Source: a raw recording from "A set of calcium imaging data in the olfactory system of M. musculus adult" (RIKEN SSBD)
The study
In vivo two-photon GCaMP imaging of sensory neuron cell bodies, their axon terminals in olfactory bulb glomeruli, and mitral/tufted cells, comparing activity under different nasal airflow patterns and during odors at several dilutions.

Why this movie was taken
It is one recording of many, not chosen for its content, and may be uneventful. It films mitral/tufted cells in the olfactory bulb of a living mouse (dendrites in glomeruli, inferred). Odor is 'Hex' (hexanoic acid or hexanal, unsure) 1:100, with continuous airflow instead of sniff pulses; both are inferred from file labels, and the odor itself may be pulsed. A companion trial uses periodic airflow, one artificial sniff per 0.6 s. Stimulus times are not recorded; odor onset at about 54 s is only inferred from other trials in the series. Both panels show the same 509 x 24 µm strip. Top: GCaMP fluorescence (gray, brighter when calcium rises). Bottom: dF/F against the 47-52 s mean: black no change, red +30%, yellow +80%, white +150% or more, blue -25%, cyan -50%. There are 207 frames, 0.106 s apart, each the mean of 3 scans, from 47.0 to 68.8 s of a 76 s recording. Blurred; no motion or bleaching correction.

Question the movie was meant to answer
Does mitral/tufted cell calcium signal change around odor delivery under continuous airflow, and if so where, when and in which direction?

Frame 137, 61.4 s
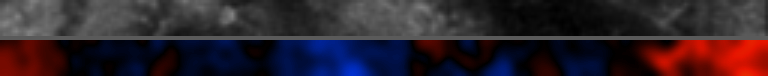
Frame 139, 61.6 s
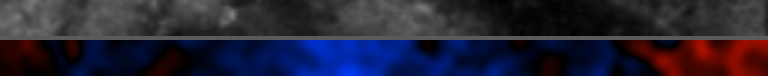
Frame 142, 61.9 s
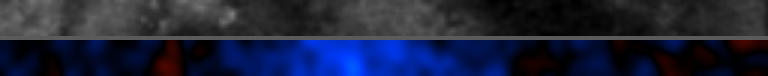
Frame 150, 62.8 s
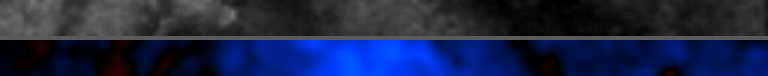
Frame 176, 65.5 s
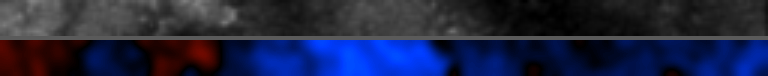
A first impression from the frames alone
Suppression of central tufts after the response lasts more than 7 s. Calcium falls smoothly through rest, settles about 25% below it, and is still about 20% below at the end. The far right settles about 12% below, while the left glomeruli stay near rest with their fine structure intact. This outlasts GCaMP decay and a typical brief afterhyperpolarization. The companion trial is reported to show deeper suppression in the same glomerulus. Adapted tonic or airflow-driven sensory input and prolonged local inhibition are both plausible.

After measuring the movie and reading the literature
Smell response leaves one glomerulus quiet for seconds
After a several-second odor response ends, one patch of olfactory bulb dendrites drops well below its starting calcium level and stays there for about 7 seconds, and in a second trial its airflow rhythm almost disappears while left-hand patches keep theirs.

What removes the activity cannot be decided from these films: there is no record of sensory terminals, no block of inhibition, no blank trial and no airflow trace. What can be shown is that one glomerulus goes quiet.

In both of 2 trials on the same strip, calcium in the central glomerulus falls well below its resting level after the odor response. In the main film it crosses baseline at frame 136, is lowest near 63.9 s (-39% in the gray panel) and remains -27% at the end, about 7.5 s later; no later frame returns to the pre-odor range. The size depends on the unknown detector offset (-24 to -38% for plausible offsets), the sign does not. The far right falls less and later. The left side stays near or above rest with its fine structure preserved, which argues against focus, motion and bleaching. Spontaneous fluctuation in the centre also collapses, from 5.6% to 1.1%.

The periodic-airflow trial shows what kind of activity is lost there. Before odor the centre follows the 0.6 s airflow rhythm at 27.5% of baseline; afterwards 1.5%. Three left regions keep a rhythm above noise, two of them stronger than before, so the air had not stopped. The fluorescence ends below its lowest point between sniffs.

Loss of airflow-linked excitation is therefore the leading explanation, at about 65%. Across 39 column bins, the fall in the main film tracks the rhythm measured in the companion (rho -0.91). But the evidence is mixed. Across 8 regions, odor response predicts the fall equally well; outside the centre it predicts it better (-0.93 against -0.77); and two regions with nearly equal rhythms dip by 5 and 25%. In the continuous trial no rhythm is visible beforehand, so a tonic airflow drive is assumed there.

Adapted sensory neurons would be the simplest source of such a loss (about 50%). Glutamate imaging found that suppressed mitral/tufted calcium usually accompanies reduced glutamate (PMC8059884), and prolonged odor lowers peripheral input (PMC4585128). Prolonged inhibition or afterhyperpolarization remains a real alternative (about 35%).

Only the archive record could be read, and the likely source paper may plot these traces. The nearest paper opened, PMC8059884, covers suppression largely during odor. What seems left is the several-second loss of both resting calcium and airflow rhythm in one glomerulus, the rhythm part resting on a single trial. The search was limited. I score it as a new case of a known kind.

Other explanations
1. Prolonged local or recurrent inhibition or intrinsic afterhyperpolarization as the main cause: about 35%. For: odor response size predicts the dip as well as or better than rhythm outside the centre. Against: L2 is strongly driven yet spared; no recovery for several seconds in the companion. Not separable here.
2. Focus, motion, bleaching: about 4%. Left fine structure correlates 0.98, shifts mostly <=0.35 px (0.6 px in one patch), left rises, centre partly recovers. Fine structure in the centre itself does weaken (correlation 0.74, contrast ratio 0.53), expected from dimming but also what local defocus would give; no calcium-insensitive channel.
3. Elevated 47-52 s baseline as full account: about 5%. Trough is below every baseline frame and, in the companion, below the lowest point between sniffs (36.6 vs 64.6 gray units). Only 7 s of baseline was supplied.
4. Airflow stopped after odor: about 5%; against, for the companion only: L1, L2, M keep rhythm. Untestable in the continuous trial.
5. Residual odor inhibiting the receptors: about 10%, untested (could act within 1 or the sensory explanation).

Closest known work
NEAREST: PMC8059884 (opened). Same: suppressed mitral/tufted calcium nearly always goes with glutamate below baseline, attributed among other causes to OSN adaptation; biphasic excitation-suppression glutamate responses in 3.5% of pairs. Differs: suppression scored from odor onset to 0.5 s after offset; no link to airflow rhythm in the passages read. Left as new: a fall lasting about 7 s after odor together with loss of the airflow rhythm in the same glomerulus (rhythm part in 1 trial).
PMC8474650 (opened): output adapts more than input; 2/500 glomerular measurements show off-activity then suppression; most return to baseline.
PMC4585128 (opened): after 30 s odor, later odor responses fall but nerve-evoked ones do not. Tests odor responses, not resting activity.
PMC7378796 (opened): sniff-locking in OSNs and mitral/tufted cells; no post-odor loss in passages read.
PMC6597857 (opened): artificial inhalation; clean-air responses in 9.5% of superficial tufted and 0 of 89 mitral cells.
PMC3610170 (opened): offset responses can follow sniff changes.
PMC6397952 (opened): concentration-decrement coding per sniff.
PMC8275716, PMC4672005 (opened): no match in passages read.
PMC4463813 (not opened; abstract): mitral cell afterhyperpolarization.

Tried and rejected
Duplicate or saturated frames (none; 0.06%). Drift, focus. Baseline drift or high baseline. GCaMP decay: tau 0.44 s then far below baseline. Depth follows resting brightness: rho 0.06. Processing: blur and 3-scan averaging cannot create a sustained regional fall; offset and gamma change its size (-24 to -38%) but not its sign, nor the rank relation (-0.85 to -0.91). The excerpt (47-68.8 s) could hide earlier drift and does cut off recovery. NOT rejected: depth follows odor response. Withdrawn from my first draft: that L2 is spared because its rhythm is weaker; R2 has the same rhythm and dips. The dark strip x 500-580 was not interpreted. The last literature search was refused.

